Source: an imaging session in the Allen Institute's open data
# Cells that fire in the gaps: excitatory neurons of four visual areas in a running mouse

When a picture that has been flashing on a screen fails to appear, most excitatory neurons in visual cortex have nothing to say. In this mouse a small group, most common in the anterolateral area, fired harder than at any point in the normal picture cycle. They look like detectors of a broken expectation. Yet they began to fire before anything had gone wrong, and they nearly fell silent when the mouse stood still. They behave more like cells that running drives and pictures suppress.

The session held two other surprises. The mouse ignored most changes to one particular picture, although her cortex registered them clearly. And just after each reward, primary visual cortex all but skipped the next picture.

## The circuit and the task

Primary visual cortex (V1) feeds a ring of higher visual areas, including the lateromedial (LM), anterolateral (AL) and anteromedial (AM) areas. Excitatory neurons in the upper layers carry much of the traffic between them. Here 631 such neurons were imaged together, about 11 times a second, with the calcium indicator GCaMP6f: 245 in V1, 129 in LM, 127 in AL and 130 in AM. All four areas were sampled 270–300 µm deep, and V1 and AM also near 180 µm. "Activity" means calcium events, an indirect measure of firing. An area's activity is the sum over its cells, in which the few most active weigh heavily.

The mouse, a five-month-old female, was head-fixed on a running disc. One of eight natural pictures flashed for 0.25 s, followed by 0.5 s of grey, and repeated until it was replaced by another. Licking after a change earned water, and licking too early postponed the change. Two hundred flashes were omitted at random, though never just before a change. This was her third session with these pictures. For about 40 minutes she ran most of the time and caught 161 of 193 changes, typically within 0.30 s. In the last 20 minutes she caught 4 of 53. Results on changes come from the working period unless stated otherwise.

## Gap cells recover between pictures

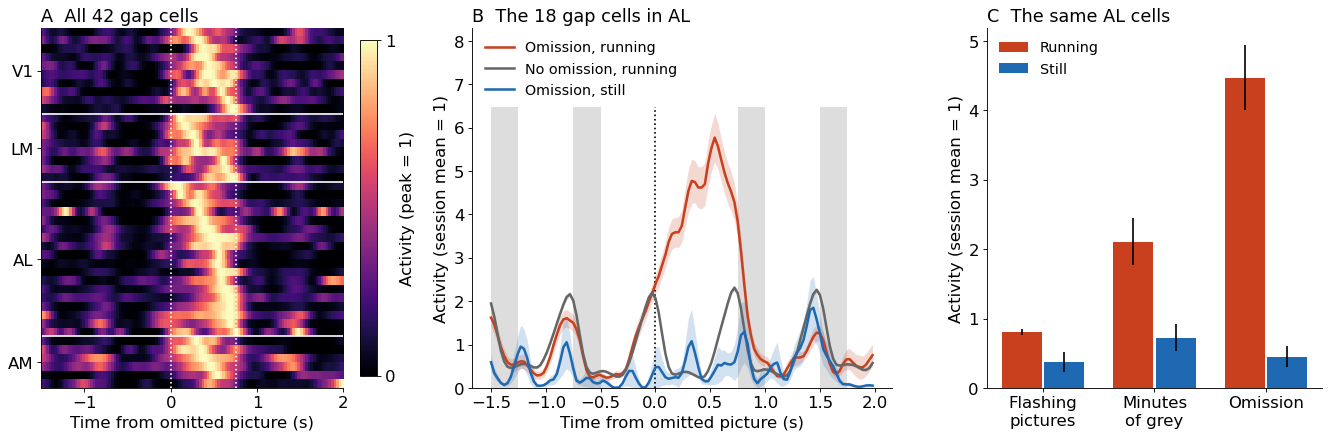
*Activity around an omitted picture. Grey bands mark pictures. Shading and error bars are standard errors.*

Forty-two cells, 7% of the total, were reliably more active during an omission than during the flash before it. These gap cells made up 14% of AL, against 4% of V1, 6% of LM and 5% of AM. Almost all lay at the deeper level, but even there V1 and AM reached only about 6%. They were not a product of selection: all 29 cells picked on half of the omissions repeated the behaviour on the other half, with a sevenfold increase on average.

In AL they were strong enough to reverse the response of the whole population. An omission lowered summed activity to 63% of the preceding flash in V1 and 70% in LM, and left AM about unchanged. It raised AL to 153%. The 18 gap cells supplied 83% of that activity. With every cell weighted equally, AL merely held level, so this is the work of a loud minority.

Their timing shows what they do. In an ordinary cycle the AL gap cells were quiet during the picture and began to climb about 0.25 s after it ended. They reached twice their session average by the time the next picture arrived, and that picture shut them down within about 0.15 s. When it failed to arrive, the same climb simply continued, to nearly six times average half a second later. Across all four areas, 38 of the 42 cells were more active late in an ordinary gap than just after picture onset.

The signal came from the cell bodies. Raw fluorescence in the AL gap cells rose by about 20% during an omission, while the surrounding mesh of axons and dendrites rose by 2%. Running speed and brain position hardly changed until the next picture appeared.

Electrode recordings in this task likewise found that firing in visual cortex ramps through an omission without any break at the expected time (Science Advances, 2025, PMC12094227). The likely mechanism is release from inhibition: each picture suppresses these cells, and an omission gives them longer to escape.

## Running opens the gate

The AL gap cells reached 4.5 times their average activity during the 143 omissions when the mouse was running, and 0.45 times during the 32 when she was still. Seventeen of the 18 cells shared this preference. Gap cells in the other areas leaned the same way, by factors of 2.5 to 5.

Stillness came mostly late in the session, but the hour does not explain the difference. Within the last 20 minutes, when the mouse had stopped working, the values were 3.8 running and 0.5 still. Nor did a wide pupil substitute for running. Still periods with a larger pupil than is typical of running gave only 0.6.

The same cells were active when no picture was due at all. During minutes of plain grey screen after the task, they fired at 2.1 times average while the mouse ran and 0.7 while she rested. Running amid flashing pictures gave 0.8, so the picture stream held them below their level on grey for the same behaviour.

One result resists the simplest account. Omissions drove the gap cells about twice as hard as steady grey did. Pure relief from suppression should only return them to their grey-screen level. The excess could be a rebound from inhibition, or a real contribution from expectation. With only one flash rhythm, the two cannot be separated.

Other work points to a candidate circuit. VIP interneurons free excitatory cells by inhibiting somatostatin interneurons. They are active during running and suppressed by high contrast (Millman and colleagues, eLife, 2020). With familiar pictures they ramp between flashes and through omissions, a pattern reported to be rare in excitatory cells (Garrett and colleagues, eLife, 2020). My guess is that gap cells are the excitatory neurons most tightly governed by this circuit. The match is imperfect, since VIP cells in the latter study ramped in stationary mice too. No interneurons were recorded here.

## A pause partly imitates a change, most of all in AM

As is usual in this task, a new picture evoked more activity than the same picture repeated. Leaving gap cells aside, the response in the first quarter second was 2.5 times larger in V1, 3.0 in LM, 2.5 in AL and 3.3 in AM. On missed changes, where drinking did not interfere, the extra response was gone within one or two repeats.

Omissions show how quickly this adaptation wears off. After 1.25 s of grey instead of 0.5 s, the unchanged picture evoked 1.3 times its usual response in V1, 1.5 in LM, 1.4 in AL and 2.2 in AM. One missing flash thus restored about half of the extra activity that a change evokes in AM, and about a sixth in V1. The rise in fluorescence showed a fuller recovery, especially in V1, so the areas may differ less than this.

The mouse was fooled too. When she had not been licking beforehand, she licked at 40 of 80 pictures that followed an omission, against 5% of ordinary repeats. She rarely licked during the omission itself. A model in which synapses weaken with use and recover during pauses predicts this error (Hu and colleagues, PLoS Computational Biology, 2021).

The recorded cells did not, however, reliably predict which pauses would fool her. AM's response was 2.2 times normal when she licked and 2.1 when she did not, and the gap cells were no more informative. Weighting AM's cells equally gave a hint of a difference, 2.7 against 1.9, but she was already braking to lick by then. Recovery from adaptation may create the temptation, but these 80 cases do not show what settled each one.

## The cortex registers a picture that the mouse ignores

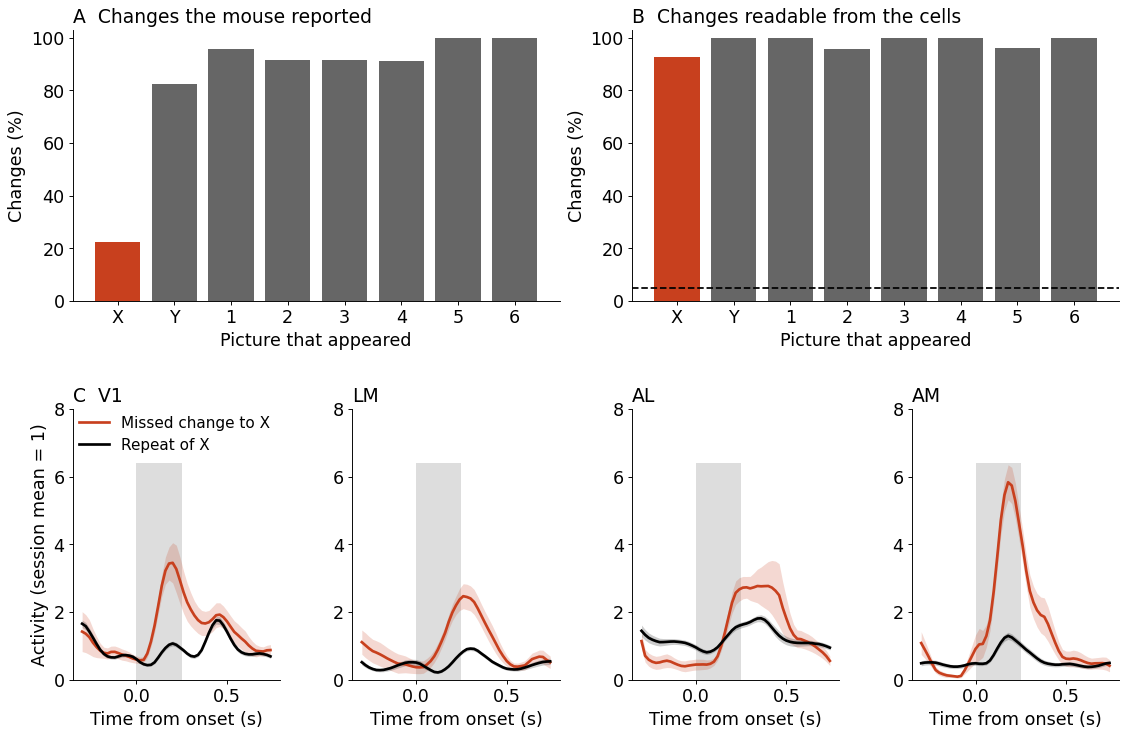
*Behaviour and cortex compared for each picture. The dashed line is the readout's false-alarm rate. Lower panels leave out gap cells.*

The mouse reported only 6 of 27 changes to one picture, here called X. She reported 155 of 166 changes to the other seven. She could tell X from the rest, since she caught all 26 changes away from it.

Her cortex had the information. On the 21 missed changes to X, V1 responded 3.3 times as strongly as to repeats of X, LM 3.7 times and AM 4.2 times. AL's early response was only 1.2 times as strong in total, but 4.5 times with its cells weighted equally. A readout, meaning a weighted sum of the cells tested on trials it had not seen, detected 19 of the 21 missed changes while mistaking 5% of repeats for changes. Because the mouse neither licked nor stopped on these trials, the signal cannot be a by-product of her response.

A simple threshold on that signal does not explain her choices. About 30% of the changes she did report produced a weaker readout than the typical missed X. Signal strength may still matter, since the six reported changes to X gave stronger readouts than the missed ones. But most came early in the session, and her braking overlaps the measurement.

Familiarity is a possible cause. As I recall the Allen picture sets, X and a second picture, Y, were carried over from training, while the other six were recent. The session's records do not confirm this. X and Y did evoke the two weakest change responses in LM, and were the two least often reported. A mouse that had come to lick for newness would neglect both. Against this, she caught 19 of 23 changes to Y, and V1's summed response was ordinary for X and strongest of all for Y.

She also made almost no false licks while X was repeating: about 1% of flashes, against 4–9% for the other pictures. My guess is that circuits downstream treated X as a cue to hold back.

## V1 skips a picture after each reward

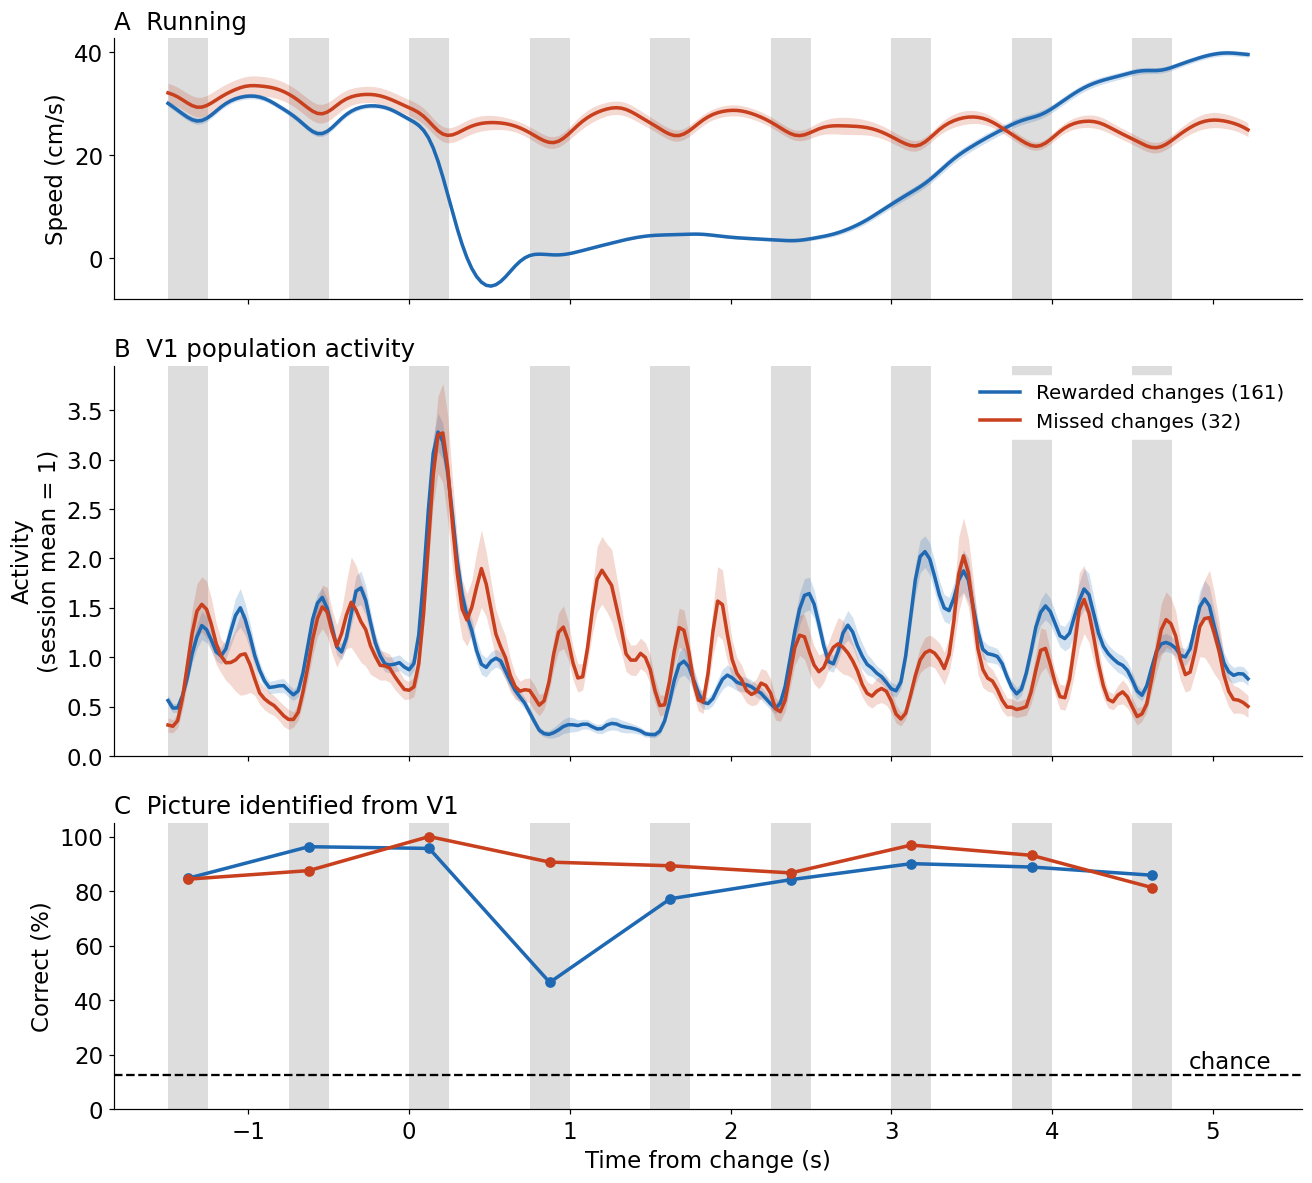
*Rewarded and missed changes start with the same V1 response and then diverge. Grey bands mark pictures.*

After a correct lick the mouse braked hard and drank. The next flash came 0.75 s after the change, and V1 barely answered it. Activity fell to 24% of that for an ordinary repeat (95% interval 19–31%), with a similar loss at both depths. After missed changes it was 107%, or about 80% for the 11 misses not involving X, so adaptation to the new picture explains little of it.

The higher areas dipped too, but less. Leaving gap cells aside, LM kept 65% of its usual activity and AM 57%. AL kept 66%, apart from one exceptionally active cell that fired as pictures ended and alone lifted the total to 144%. V1 also lost information. Its cells identified the picture on 96% of rewarded changes but on only 46% of the following flashes, against 91% after misses. Activity recovered over the next two flashes, while the mouse was still drinking. It overshot to 145% three seconds after the change, as she set off running again.

Stillness and licking account for only part of the pause. Standing still left V1 at 60% of its running level, and licking while still without reward left it at 57%. Braking alone produced no dip: after 25 false licks with an equally sharp drop in speed, V1 answered the next flash at 104%. Cells that had been silent on the change were suppressed just as much, so they were not simply exhausted. The eye stayed open. The brain did shift as the mouse braked, but the median V1 cell dimmed by only 2%, which makes loss of focus an unlikely explanation.

Electrode recordings in this task have reported mainly suppressive signals around reward across visual cortex, most of all in V1 (Frontiers in Behavioral Neuroscience, 2026, PMC13752079). A brief wave of inhibition, or a withdrawal of thalamic drive, could produce the pause seen here. After false licks the mouse soon ran on, so the trigger could be either the water itself or staying stopped to drink it.

## Each picture is represented twice, by many cells

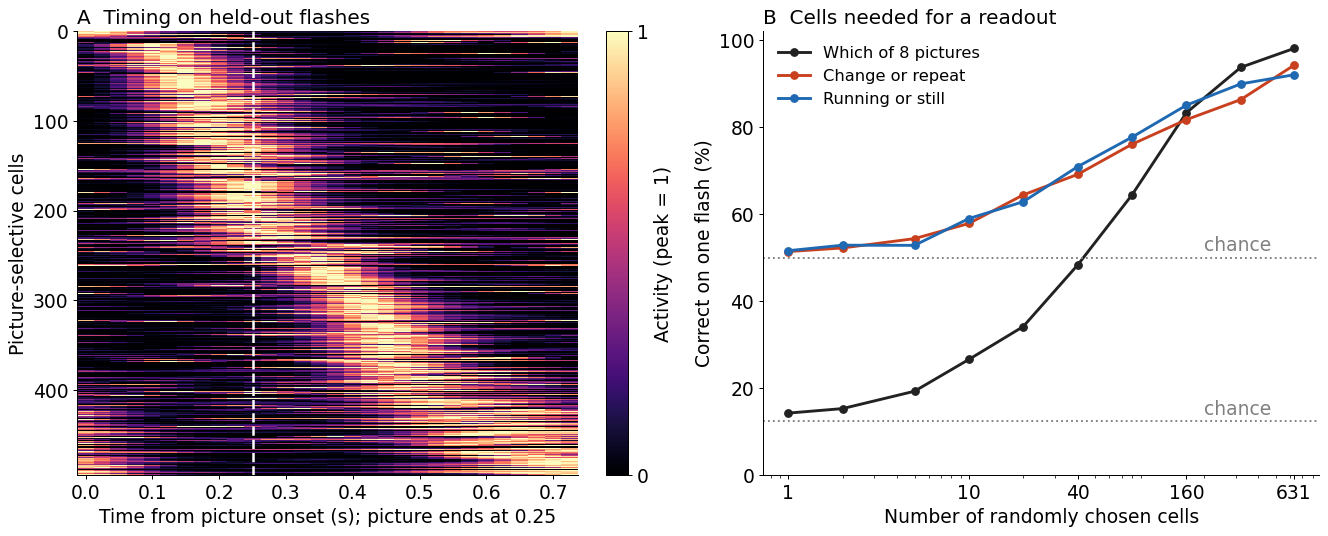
*Left: each cell's response to its best picture, ordered using separate flashes. Right: readout accuracy as cells are added.*

Most cells, 495 of 631, distinguished among the pictures, but many did so after the picture had gone. Of 361 cells with reproducible timing, 173 peaked in a first wave about 0.20 s after onset. Another 150 peaked near 0.44 s, about 0.19 s after the picture ended. The remaining 38 peaked around the end of the gap. The second wave was not lingering calcium, because raw fluorescence in those cells began to rise only after the picture disappeared.

The first wave identified the picture on 95% of flashes and the second on 87%, where chance is 12.5%. A readout built on the first wave scored only about 43% on the second. The later pattern is therefore largely a different one. It probably arises because the return to grey reverses local contrast and drives a different set of cells. Little of it lasted. During omissions the preceding picture could be named 29% of the time, and behaviour and time in the session alone gave 20%.

Small random groups of cells carried little. Forty cells identified the picture on 48% of flashes, 160 on 83%, and all 631 on 98%. The same numbers of cells told change from repeat with 69%, 82% and 94% accuracy, and running from rest with 71%, 85% and 92%. The higher areas carried more about changes than V1. Eighty cells from any one of them gave 81–86% accuracy, against 69% for 80 V1 cells, which also produced the fewest calcium events.

## Over the hour, change responses fade and AM depends on state

Between the first and last thirds of the working period, the change response weakened. With cells weighted equally it fell by 37% in LM, about 30% in AL and AM, and 21% in V1. Only in LM was the fall also clear in summed activity, which dropped by 31% for changes and 22% for repeats. Performance did not suffer: leaving out X, the hit rate went from 94% to 98%. The decline may be slow habituation to pictures that were still fairly new. Fluorescence also dimmed by up to about 5%, so some optical drift cannot be excluded.

When the mouse stopped working, she did not appear drowsy, apart from one three-minute lull. Her pupil, which widened throughout the hour, was a quarter larger in area on average, and she alternated running with rest. She kept touching the spout, mostly while running and no longer in time with the pictures. These contacts postponed changes, so most late changes found her standing still.

On those 36 changes, V1 and LM still responded about three times as strongly as to repeats. AM's ratio fell to 1.4, yet was 2.8 on the 12 late changes during running. At rest, AM's response to a change was about half as large, and its background activity between pictures doubled. The sample is small, but it suggests that AM's change signal depends on locomotion more than on working for water.

All of this comes from one mouse, with one patch of each area, so differences between areas may partly reflect which part of the screen each patch saw. Within that limit, V1 and LM went on signalling changes whether or not the mouse acted on them. Much of the rest followed her movements and rewards: whether AL filled the gaps, how sharply AM marked a change, and whether V1 answered the next picture.

